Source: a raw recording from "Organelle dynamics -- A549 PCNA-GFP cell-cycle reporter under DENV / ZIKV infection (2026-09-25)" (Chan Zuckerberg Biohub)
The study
A549 human lung adenocarcinoma cells with endogenously tagged PCNA-GFP, a reporter of S-phase DNA replication foci, were left uninfected or infected with dengue or Zika virus at MOI 5 (70,000 cells seeded per well) and imaged live in 3D on the mantis correlative label-free and light-sheet microscope.

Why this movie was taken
It is one of 33 fields of the dengue well, collected for comparison with the uninfected (C2) and Zika (C4) wells; it was not chosen for what it shows. Left: PCNA-GFP fluorescence (white), a projection that may not span the cells' whole depth, reduced in size, gamma 0.55; the brightest parts can saturate. Right: label-free phase of the same field, one plane. 0.227 µm per pixel; 91 frames, 30 min apart, from 3 h to 48 h after infection, so virus was added before the first frame. No channel reports which cells are infected. Contrast is fixed; bleaching, drift and focus are uncorrected. Fields of one well can overlap, so they are not independent replicates.

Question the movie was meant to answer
How, if at all, do the PCNA-GFP signal, cell-cycle behaviour and appearance of cells in a dengue-exposed well change between 3 and 48 h after infection?

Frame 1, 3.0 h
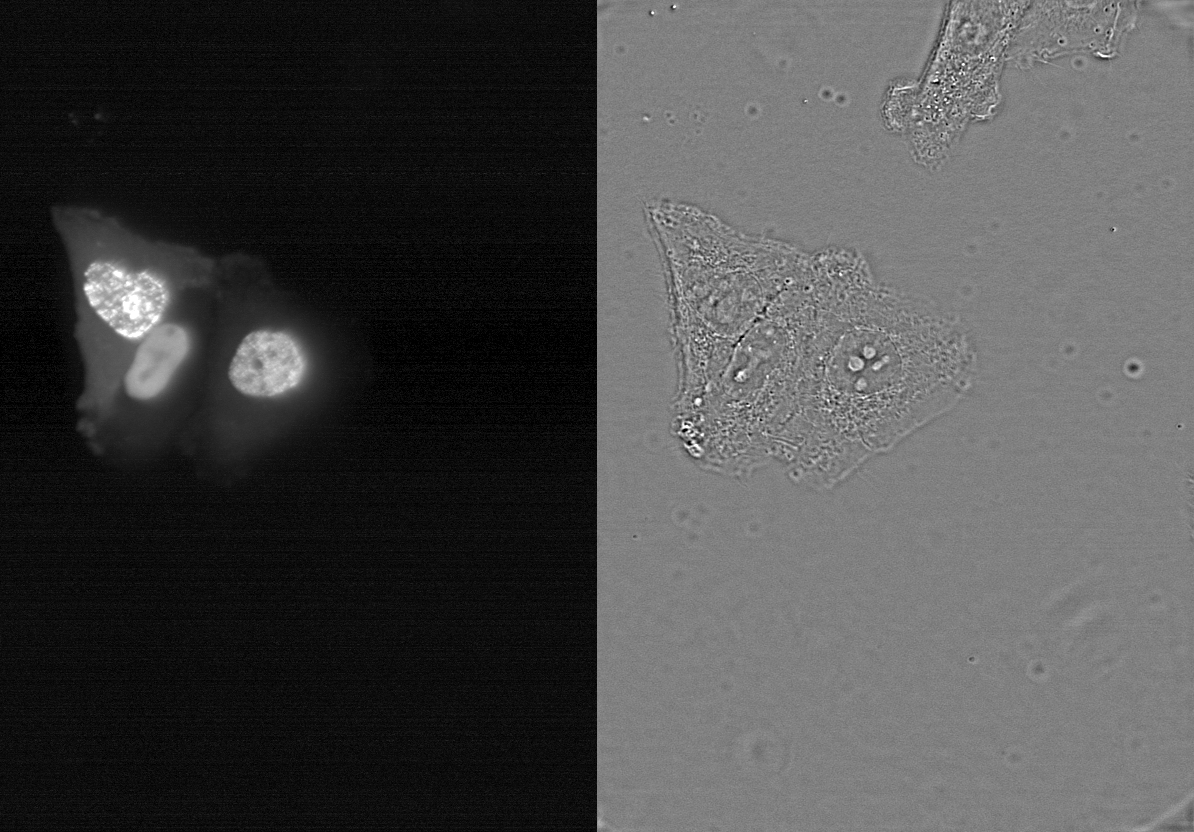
PCNA, the ring-shaped clamp that encircles DNA and holds polymerases on the template, gathers at replication factories during S phase and is diffuse in the nucleus in G1 and G2. The tagged protein therefore reports where each A549 cell is in its cycle. Dengue virus copies its RNA on remodelled ER membranes in the cytoplasm, so any effect on PCNA would come indirectly, through cell-cycle control, stress or death. The experiment asks whether such effects emerge by 48 h.

At 3 h, three touching, spread cells are out of step. The upper-left nucleus is replicating DNA, its PCNA packed into many bright foci with larger clumps inside, suggesting mid-to-late S phase. The right nucleus has a finer, granular pattern, probably earlier S. The elongated nucleus between them is smooth apart from darker areas that are probably nucleoli, so it is in G1 or G2; one frame cannot say which. The upper-left cell also holds more cytoplasmic PCNA-GFP than its neighbours.

Cells at the upper edge appear in phase but show almost no PCNA-GFP, so they may lack the tag or lie outside the fluorescence coverage. All the cells look flat and attached, with no clear damage; at this early stage that cannot tell infected from uninfected.

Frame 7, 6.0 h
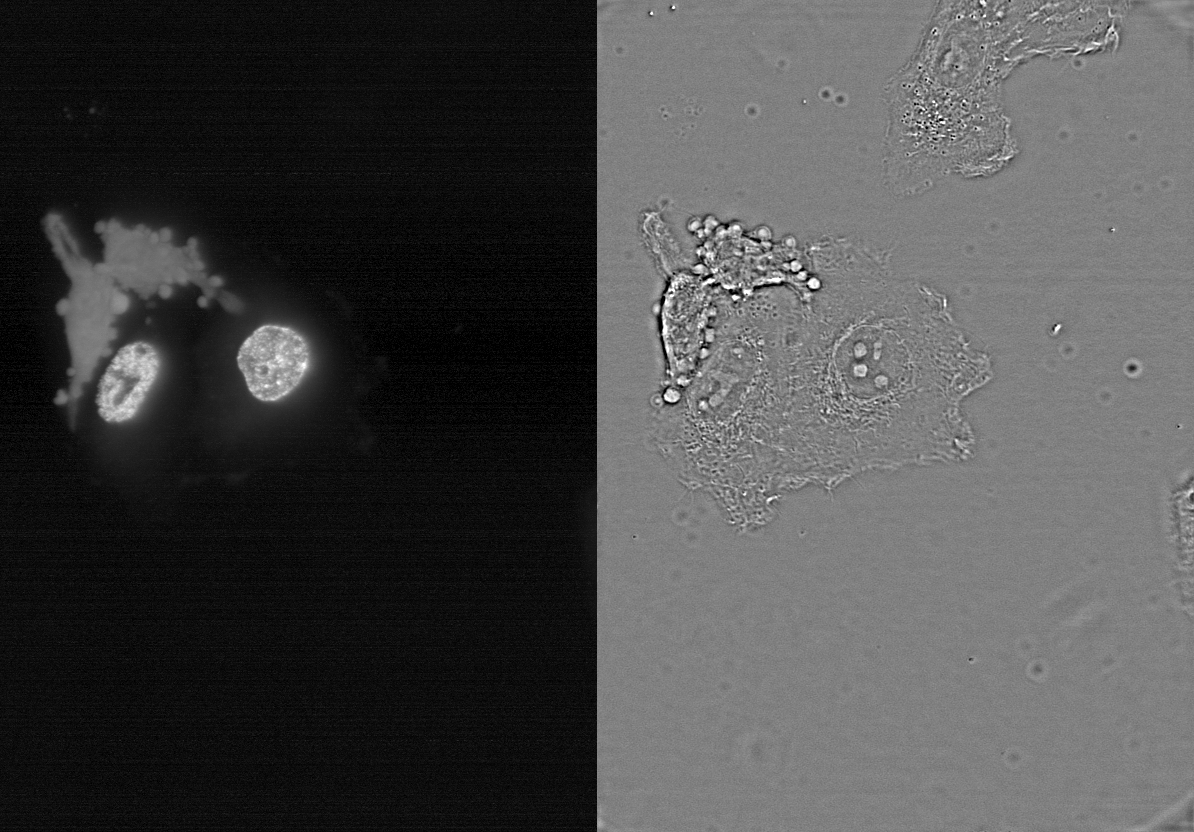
The three neighbours keep cycling. The upper-left cell finishes replication: its PCNA foci persist at 3.5 h, only a few pinpoint foci are left at 4.0 h, and none remain at 4.5 h, leaving diffuse nuclear protein excluded from nucleoli, so the clamps have been unloaded. Its nucleus indents and the cell retracts by 5.0 h. By 5.5 h it is round with PCNA throughout, as expected after mitotic nuclear envelope breakdown. That gap of about 1 to 1.5 h is a short G2. By 6.0 h it has become two blebbing bodies, probably daughters in late division, because cortical blebbing is common as cells divide and respread. Neither body has visibly reconcentrated PCNA in a nucleus, which is usual so soon after cleavage, although one frame cannot exclude a faulty division.

The elongated nucleus stays smooth through 4.0 h and fills with foci by 4.5 h. This S-phase entry settles the earlier uncertainty: it was in G1. The right nucleus remains granular, still replicating. Dengue exposure has not blocked S entry or mitotic entry here, though these cells' infection status is unknown.

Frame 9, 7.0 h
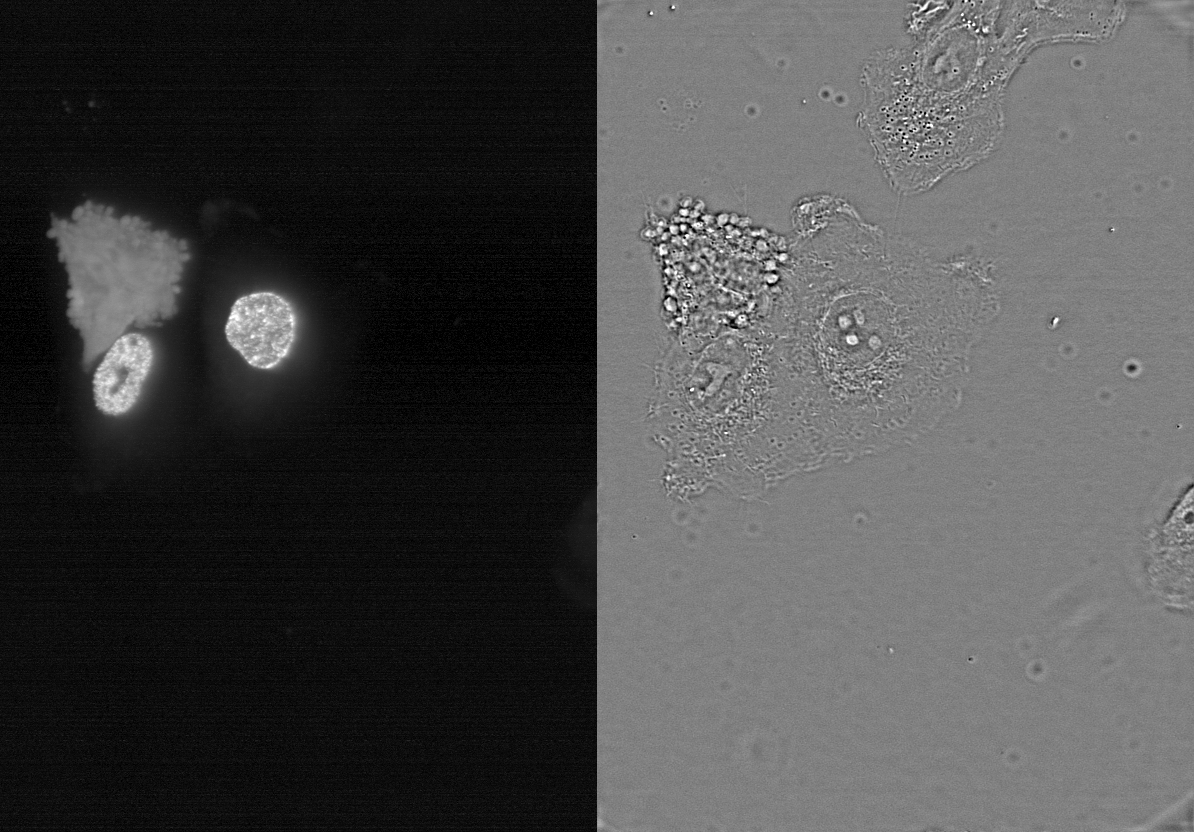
The upper-left cell has divided, and its daughters are settling side by side. Their two blebbing bodies press together by 6.5 h, and at 6.5 and 7.0 h phase shows a straight seam crossing the joined mass. The seam is probably the line where the daughter membranes meet, which argues against a regressed furrow. Blebs still cover the margins at 7.0 h as the mass broadens, as expected while the cortex relaxes after cytokinesis.

PCNA remains spread through the whole mass about 1.5 h after it was first seen dispersed, with at most faint nuclear outlines. Reforming nuclei have to import it again, and uninfected cells of this experiment likewise pass through a stage of pressed-together, blebbing daughters whose nuclei are only weakly enriched in PCNA. The delay is therefore no sign of faulty mitosis, early death or dengue.

Both neighbours keep replicating. The right nucleus now has more foci along its rim, a hint of mid S phase as peripheral heterochromatin is copied, while the elongated nucleus keeps its fine early-S pattern.

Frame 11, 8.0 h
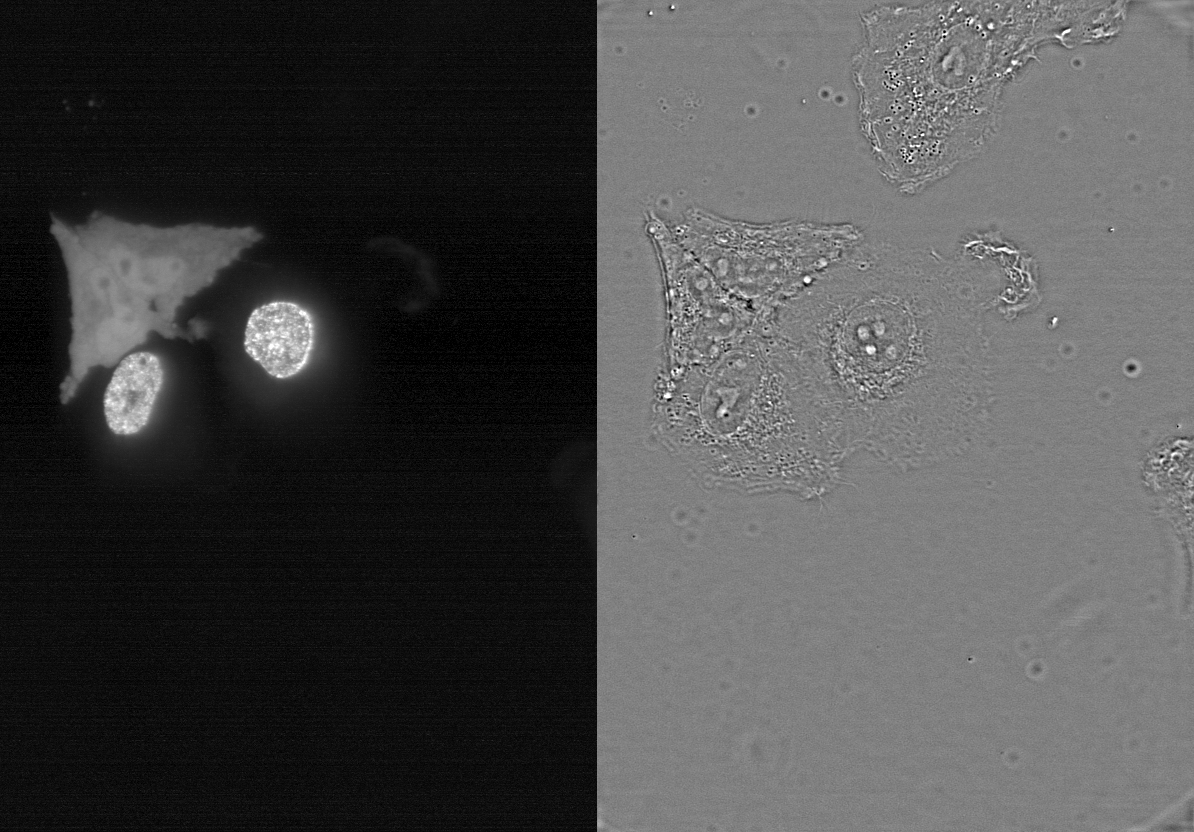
The two daughters settle into G1. They start to spread by 7.5 h, with blebs mostly left at the margins, and by 8.0 h they are flat and largely smooth. This fits the cortex relaxing and re-adhering after mitosis. The seam between them stays visible in phase, with nucleoli on both sides. Rounded gaps in the PCNA signal, distinct from 7.5 h, match these reforming nucleoli.

PCNA remains almost as strong in the cytoplasm as in the nuclei, so re-import is incomplete or this lineage simply carries more cytoplasmic protein, as its mother did at 3 h.

The right nucleus advances through S phase, adding coarser internal clusters to its peripheral foci. The elongated nucleus keeps replicating. The right cell's ruffle shifts along its free edge, showing active motility. Nothing here points to a dengue effect.

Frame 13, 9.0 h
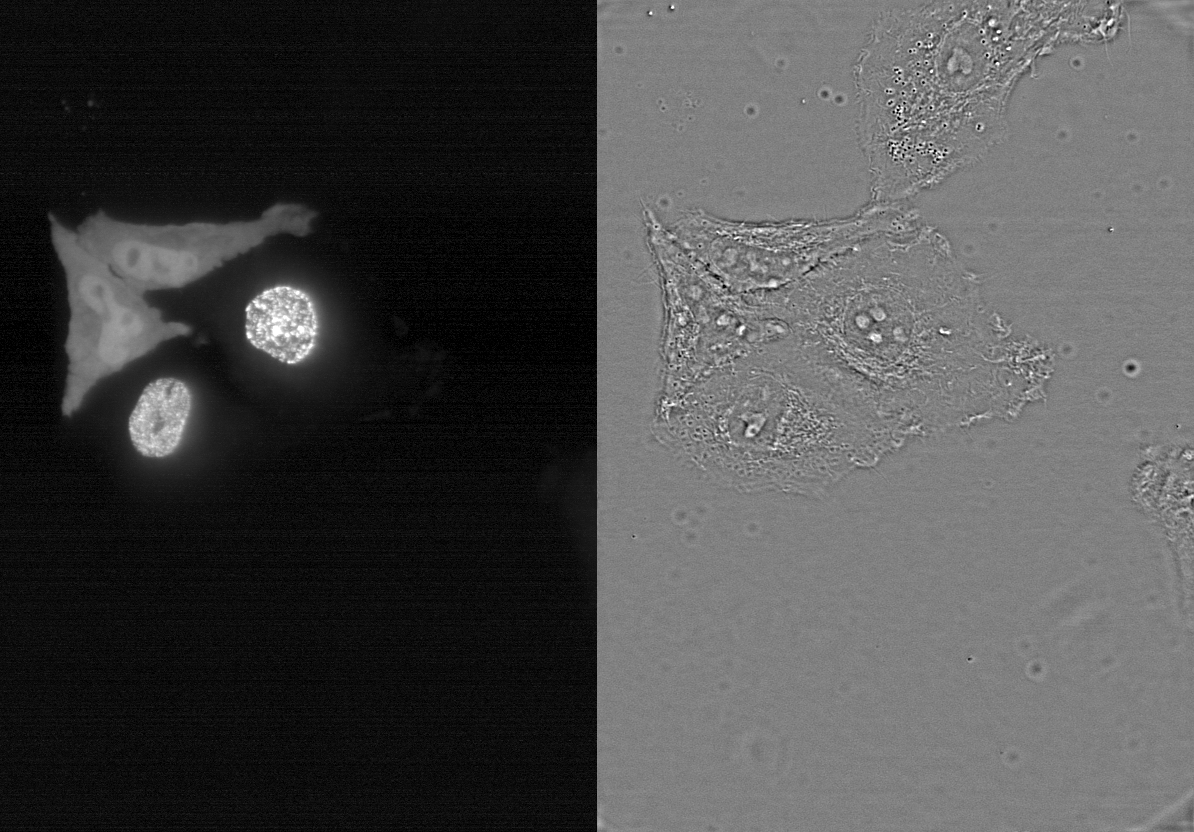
The daughters of the upper-left cell now move apart as two separate cells, confirming that cytokinesis succeeded. A PCNA-free gap opens between most of their facing edges by 9.0 h as each pulls away. The upper daughter stretches a long process toward the cell at the upper edge, and they now appear to touch.

Both daughters have rebuilt import-competent nuclei. From 8.5 h PCNA is modestly richer in the nuclei than in the cytoplasm, excluded from nucleoli and without foci, as expected in G1. The cytoplasmic pool remains high, perhaps a trait of this lineage, as in the mother, or simply slow import after mitosis. The lower daughter's nuclear outline looks irregular, perhaps lobed.

The right nucleus moves deeper into S phase: its foci become coarser and more sharply separated as diffuse PCNA between them dims, consistent with heterochromatin replication. The elongated nucleus stays finely patterned, 4.5 h after S entry. The right cell's ruffling shifts around its edge as it spreads outward. No dengue effect is discernible.

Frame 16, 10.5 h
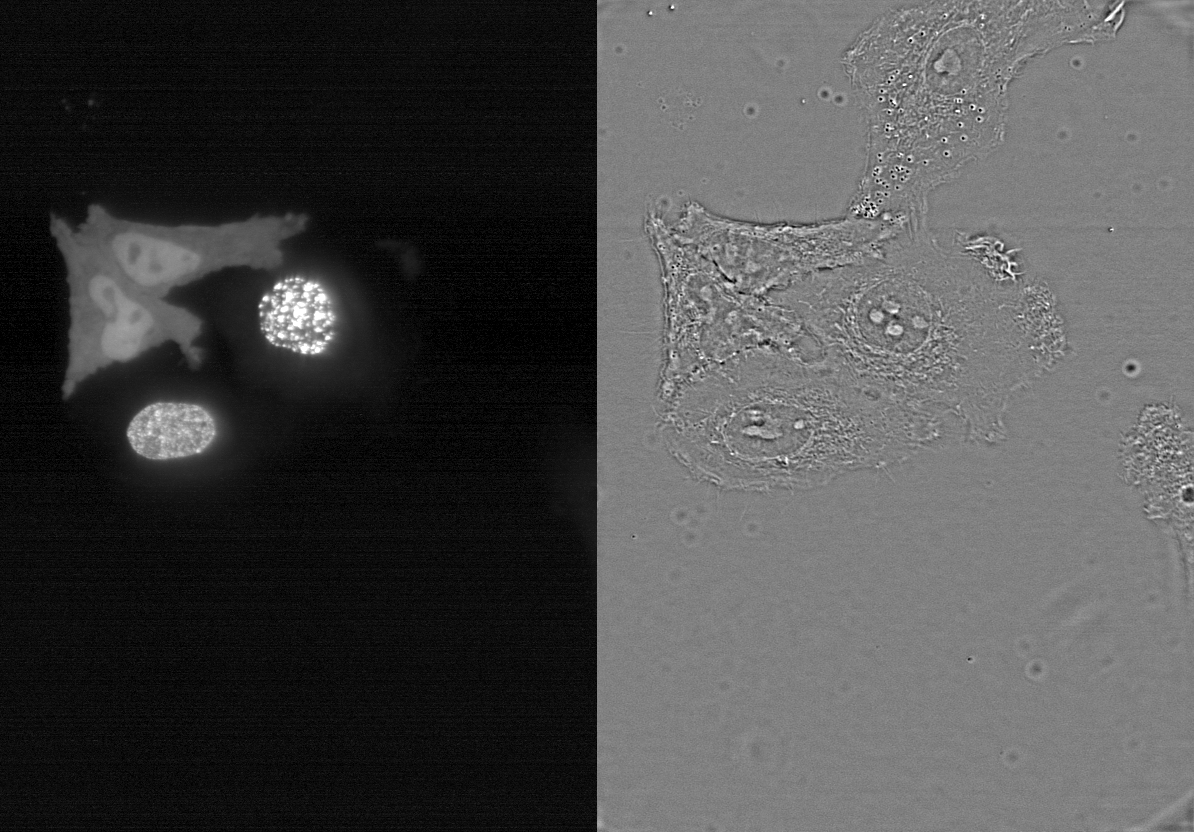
The right cell is moving into late S phase. By 10.5 h its PCNA has gathered into large, bright clusters separated by nearly empty nucleoplasm, as expected when the remaining factories work on compact, late-replicating heterochromatin. It has been replicating for at least 7.5 h. The elongated nucleus, 6 h after S entry, keeps its fine pattern. It enlarges in outline and turns until its long axis lies across the cell body, probably following cytoskeletal forces as the cell elongates the same way.

The daughters strengthen the nuclear-to-cytoplasmic PCNA contrast, which suggests import is still catching up, and neither has foci, so both remain in G1. The lower nucleus is now clearly lobed, perhaps a trace of the untidy mitosis. Their facing edges meet or overlap again, so the separation at 9.0 h was temporary.

The upper-edge cell carries its granules, possibly lipid droplets, down its extension toward the upper daughter. Still no recognisable dengue effect.

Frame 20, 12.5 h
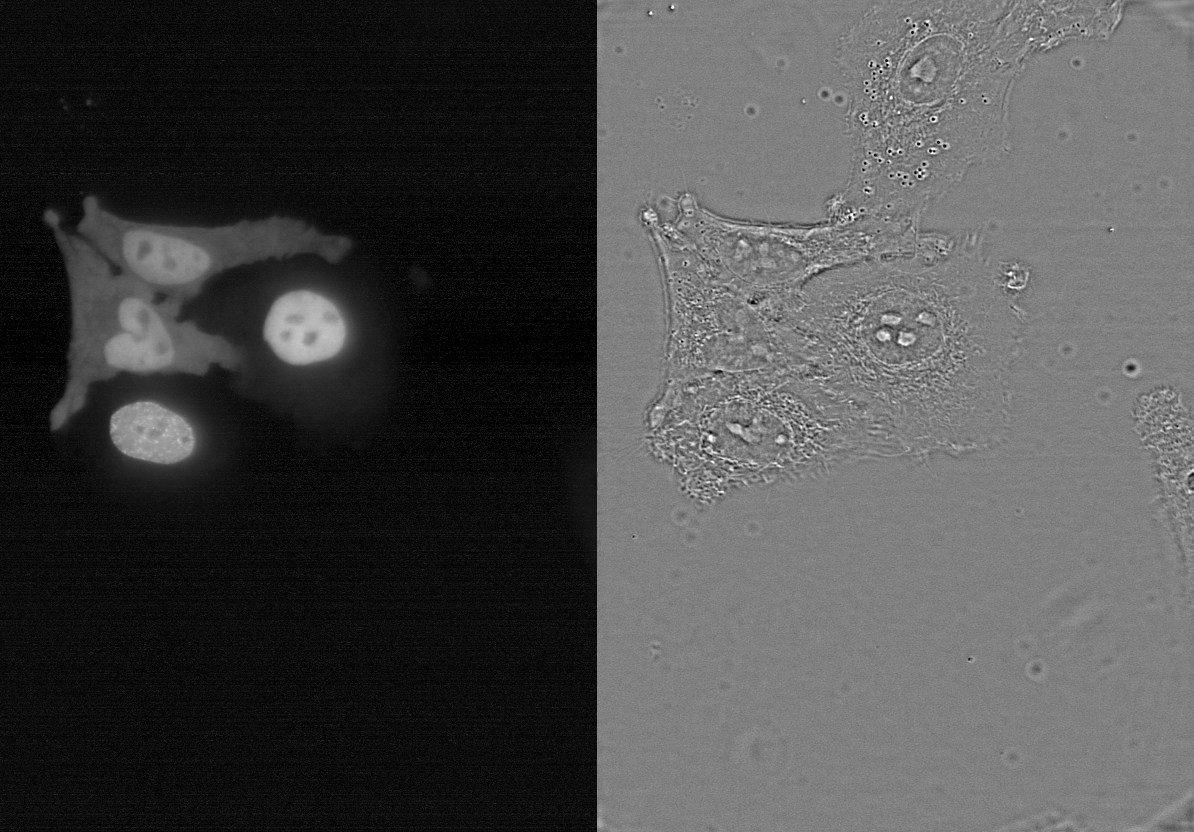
The right cell finishes replicating its DNA and enters G2. By 11.0 h fewer PCNA clusters remain and diffuse protein refills the nucleoplasm, as clamps come off finished DNA and return to the mobile pool. By 11.5 h only pinpoint foci persist, probably the last replicating sites, and by 12.5 h PCNA is smooth around clear nucleoli. S phase lasted at least 8 h here, with completion apparently unblocked.

The elongated nucleus keeps its fine foci through 11.5 h, then from 12.0 h they become sparser and weaker over a rising diffuse pool. Fewer clamps are probably loaded, about 8 h after S entry. Pinpoint foci stay sharp in the neighbouring nucleus at the same moment, so a focus change is unlikely. It has not shown the coarse late pattern of its neighbour, so I cannot tell a change of replication stage from slowed synthesis. Its cell also draws in and becomes more granular around the nucleus.

The daughters remain focus-free, consistent with G1, and partly separate again while the lower nucleus stays lobed. None of this is recognisably caused by dengue.

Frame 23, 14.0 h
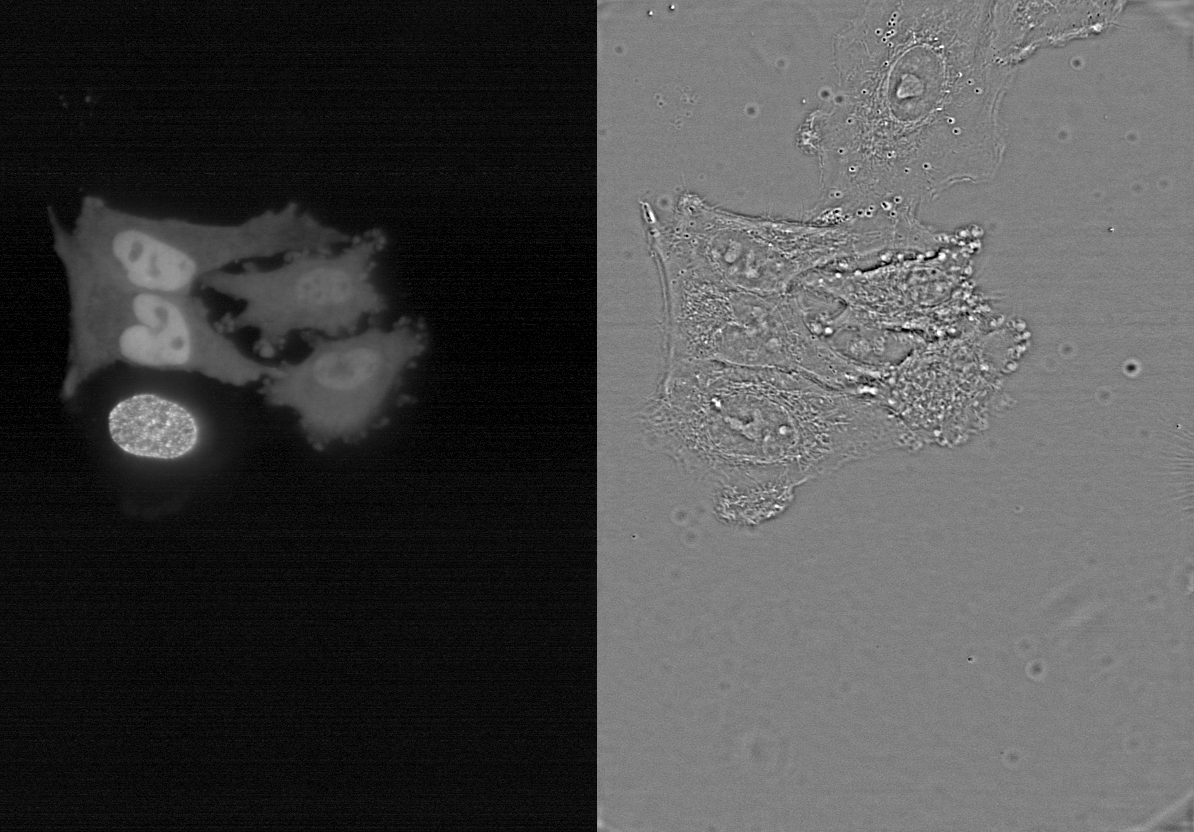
The right cell completes mitosis quickly and cleanly. Its nucleus is still intact and full of diffuse PCNA at 13.0 h. By 13.5 h the cell has rounded on radiating retraction fibres and PCNA fills it, as expected after envelope breakdown; a faint darker band across it is probably the metaphase plate, since mitotic chromatin excludes PCNA. By 14.0 h two separate daughters are already spreading, with blebs left at their margins. G2 lasted about 2 h or less.

Both new nuclei hold only slightly more PCNA than the cytoplasm, so re-import has begun but is incomplete. Their mother had little cytoplasmic PCNA, so whether they clear theirs will test my lineage-trait idea.

The elongated nucleus sharpens into many bright foci over a depleted diffuse pool by 14.0 h, about 9.5 h after S entry. Replication has therefore not wound down, as I suggested it might at 12.5 h; mid S is likelier. The older daughters remain in apparent G1. Dengue exposure has not blocked division here.

